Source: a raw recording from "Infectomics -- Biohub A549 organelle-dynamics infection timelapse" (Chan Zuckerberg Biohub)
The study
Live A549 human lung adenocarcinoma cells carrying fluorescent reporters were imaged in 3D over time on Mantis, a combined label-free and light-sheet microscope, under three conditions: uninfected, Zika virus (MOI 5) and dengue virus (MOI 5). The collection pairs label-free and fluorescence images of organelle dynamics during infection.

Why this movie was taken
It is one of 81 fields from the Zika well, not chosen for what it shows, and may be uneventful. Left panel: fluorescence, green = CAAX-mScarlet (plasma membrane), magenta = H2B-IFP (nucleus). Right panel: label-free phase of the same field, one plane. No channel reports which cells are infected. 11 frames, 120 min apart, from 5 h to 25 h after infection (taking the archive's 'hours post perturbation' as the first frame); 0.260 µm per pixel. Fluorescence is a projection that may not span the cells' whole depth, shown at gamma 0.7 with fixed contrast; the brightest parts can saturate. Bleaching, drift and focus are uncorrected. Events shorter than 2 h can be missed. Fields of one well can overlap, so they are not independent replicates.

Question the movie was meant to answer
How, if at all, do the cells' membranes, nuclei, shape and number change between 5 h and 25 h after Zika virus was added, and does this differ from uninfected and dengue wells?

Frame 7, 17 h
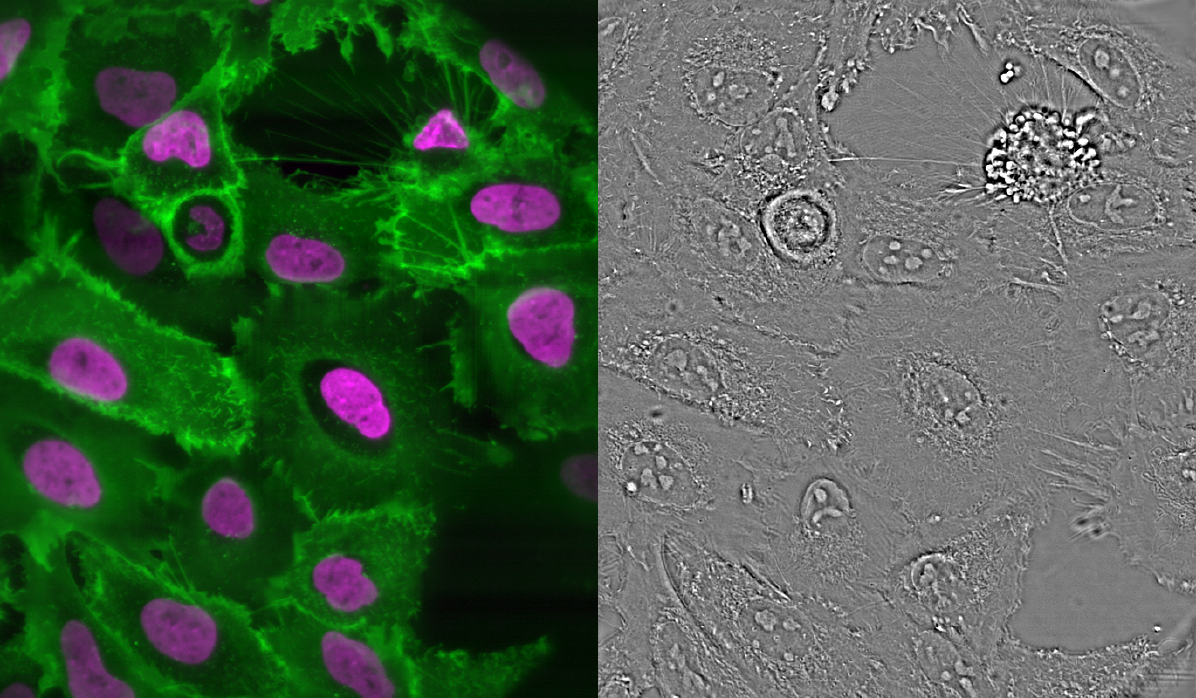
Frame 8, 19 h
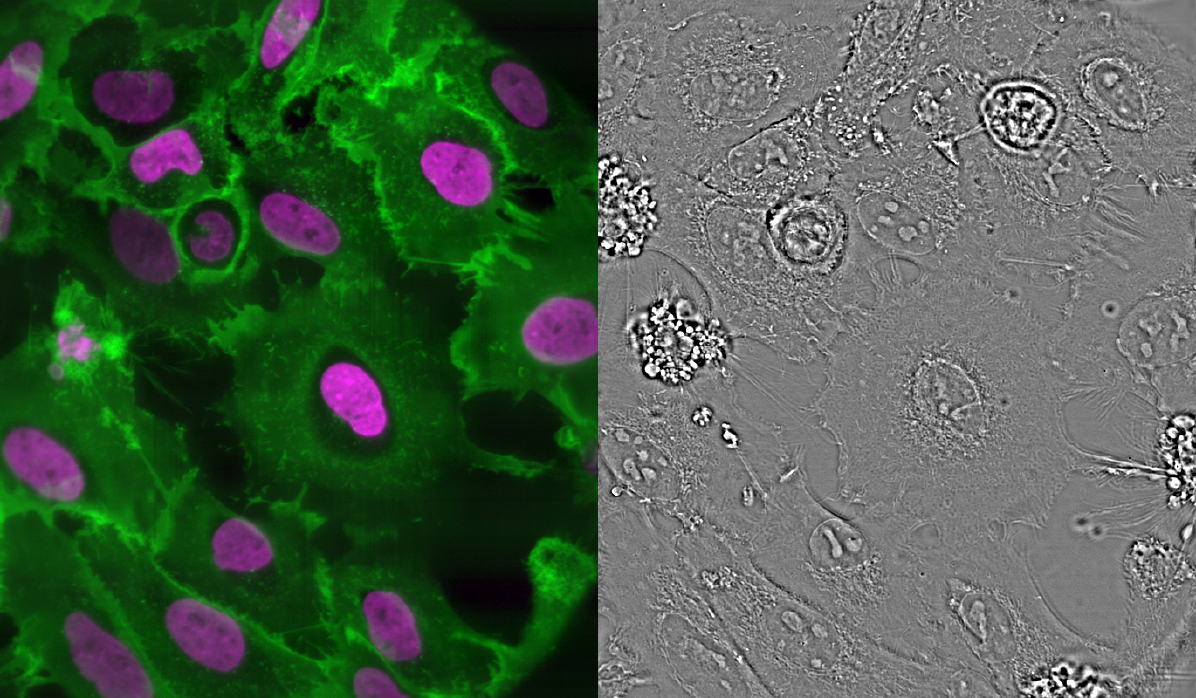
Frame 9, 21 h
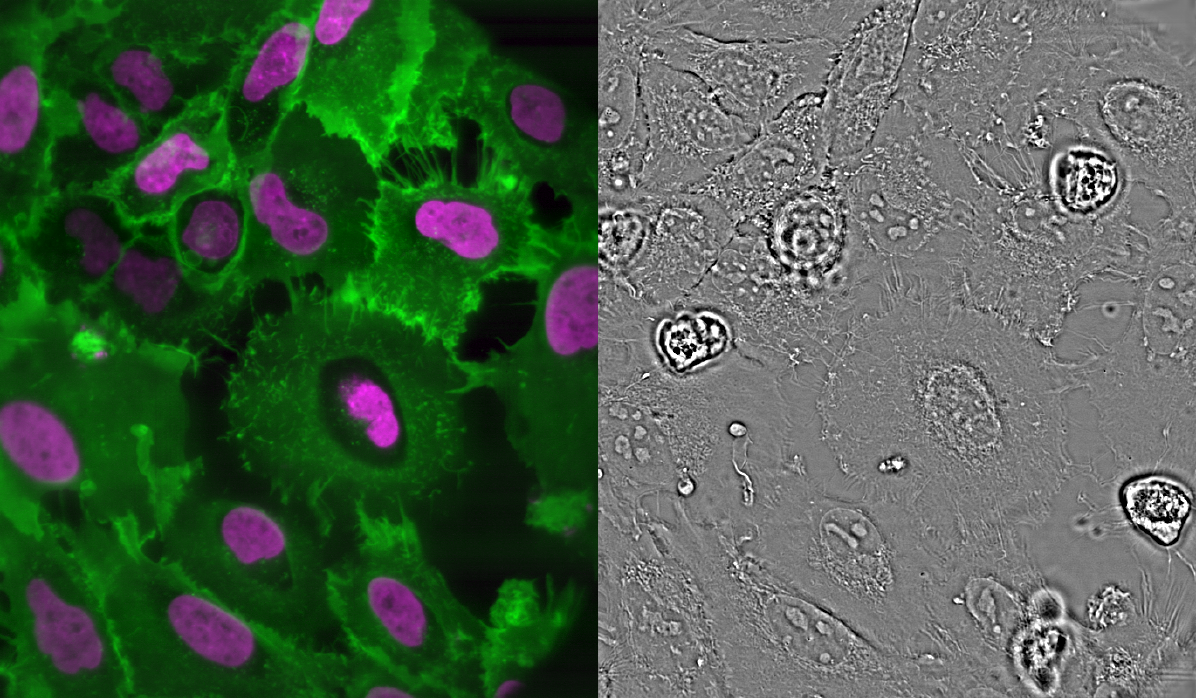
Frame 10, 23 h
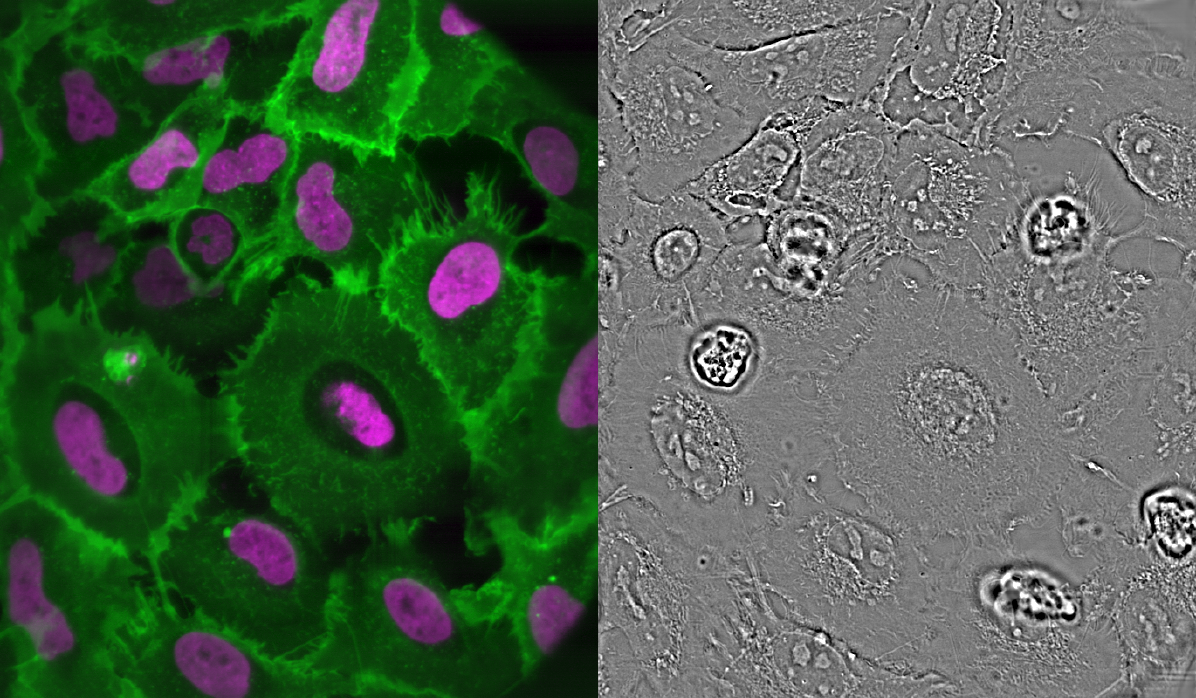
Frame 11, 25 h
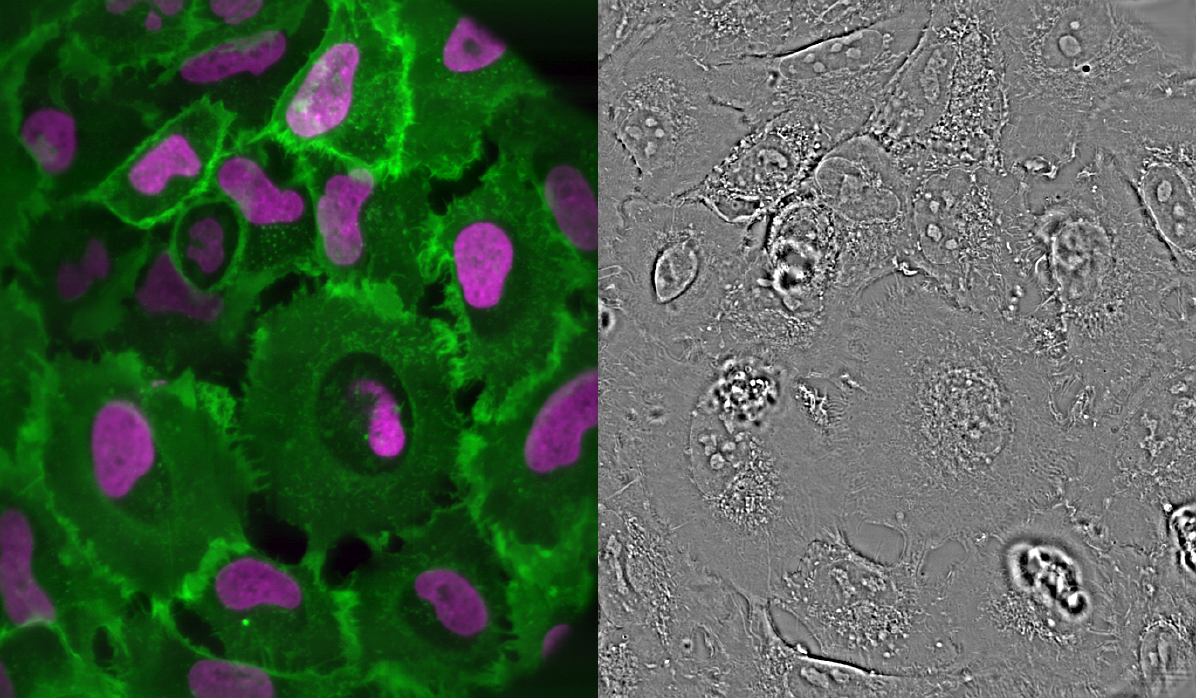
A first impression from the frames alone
An apoptotic remnant appears to travel with a living neighbour and then loses refractility near its nucleus. Frames: the round phase body left near the collapsed upper-right cell stays close to the same neighbour's nucleus from 19 to 25 h. When that cell crawls downward between 21 and 23 h, the body shifts by a similar amount in the same direction. At 25 h it lies almost over the nucleus and has changed from a bright, sharp body to a diffuse granular patch. Established: epithelial cells can engulf apoptotic neighbours. Inference: shared displacement suggests the remnant is bound to or inside the neighbour rather than drifting, and loss of refractility fits degradation or breakdown. If so, a cell that was contracting and migrating was also handling a corpse, which could bring viral material into it. The remnant has no matching compact H2B or CAAX signal, so its identity and its depth relative to the cell are uncertain.

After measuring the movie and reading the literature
Dead-cell remnant stays beside a moving neighbour
One round remnant of a dead cell stayed near a living neighbour's nucleus for six hours and then faded; its path did not clearly single out that neighbour, its depth could not be tested, and a clearer case was seen in an uninfected control well.

What could not be tested comes first: whether the remnant was inside or on top of its neighbour. The movie has one phase plane and a fluorescence projection that may miss the upper part of cells. Nothing reports infection, acidification or lysosomes. The count is one remnant and one neighbour over three steps.

A cell collapsed at 17 h, and at 19 h a sharp round body stood about 7 µm away. It stayed nearest the same living nucleus in 4 of 4 frames (about 18, 14, 14 and 2 µm). Its phase contrast halved between 23 and 25 h. These parts of the observation hold, and fixed dust excludes stage drift.

The claim that it travels with this cell is weaker. Both moved down at 21-23 h, but in the step before the body swung 16-18 µm relative to the nucleus. For 19-23 h this nucleus is the best match of 15, by a small margin (18.8 against 20.6 µm). With the by-eye 25 h point it is second (22.4 against 21.2 µm). The same measure on an uninfected body finds a clear partner: 10.8 µm, against 27.8 for the adjacent nucleus. So the test can detect co-motion, and here it does not do so clearly.

Overhang and membrane favour surface attachment. At 21 and 23 h, 16-21% of the footprint lay over cell-free gap, against 0-8% in the uninfected case, and there was no consistent membrane rim. Against this, weak histone signal is present in the body, and it ended over the nucleus. I give surface attachment 0.5 and engulfment 0.3.

The diffuse patch at 25 h is largely the nucleus: the by-eye disc is 98% nuclear. Texture there is coarser than over other uncovered nuclei, so some blurred remnant may remain. A single plane could produce the fading by focus alone, and the projection could hide histone or membrane signal in a body lying above it. Sampling every 2 h could join two different bodies.

In an uninfected field (1 of 5 other movies opened) a body moved with one nucleus and then became a perinuclear granular cluster until 25 h. That resembles engulfment more than the Zika case does and needs no virus, though it too lacks depth data. Two other movies hold looser, untracked lookalikes.

No paper accompanies the record. Epithelial engulfment of dying neighbours, including infected ones, is established; the nearest paper I opened is PMC10837083. The finding is a single ordinary event with an undecided mechanism. Depth in the archived phase volume would be the first check.

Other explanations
1) Engulfment by this neighbour, perhaps only between 23 and 25 h, with breakdown: 0.3. For: constant proximity, end position over the nucleus, contrast loss, and an engulfment-like sequence in an uninfected A549 cell. Against: overhang at 21-23 h, no membrane rim, no granular cluster kept at 25 h. Tests not available: depth stack, pH reporter, LAMP1.
2) Independent floater, or unrelated body replaced between frames: 0.17. For: 2 h gaps, large steps, a step match nearly as good for other cells. Against: nearest to the same nucleus in 4 of 4 frames.
3) Stage drift or splice: 0.03 or less. Dust marks fixed.
On the last frame, separately: the 'diffuse granular patch' is largely the nucleus's own outline and texture. Its coarser texture argues that some out-of-focus remnant remains.

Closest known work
Nearest opened: PMC10837083 (passages). Neighbouring enterocytes engulf Salmonella-infected dying epithelial cells. Same: epithelial neighbour takes up a dying, infected neighbour. Differs: bacteria, neonatal gut and organoids, uptake shown by immunofluorescence and electron microscopy.
PMC7448217 (passages opened): primary airway epithelial cells engulf apoptotic cells; no infection, no corpse tracking.
PMC5712531 (passages opened): review; airway epithelial cells clear apoptotic epithelial cells.
PMC5743670 (passages opened): review; limited work on efferocytosis and viruses.
PMC7349056 (passages opened): Zika and A549 apoptosis at low MOI and days later, mainly in RIG-I knockouts; no corpse fate.
PMC3344932 (abstract only): uptake of apoptotic HPV-positive cells by fibroblasts.
Left as new: nothing established; only the untested idea of corpse uptake in a Zika-exposed A549 culture.

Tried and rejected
Stage drift: rejected with fixed dust marks. My first reading of the phase correlation was unreliable after 17 h and was replaced. Specific co-motion: not established (1st of 15 narrowly, or 2nd of 15 with the by-eye point); the same measure succeeds on the uninfected case after hand-linking. Complete absence of H2B in the body: rejected; weak signal is present. Zika specificity: rejected by the uninfected case. The second corpse's co-motion with its final neighbour: that nucleus is not among the six best matches, so approach to a nucleus does not by itself mean attachment. Corpse rates per condition were not counted.

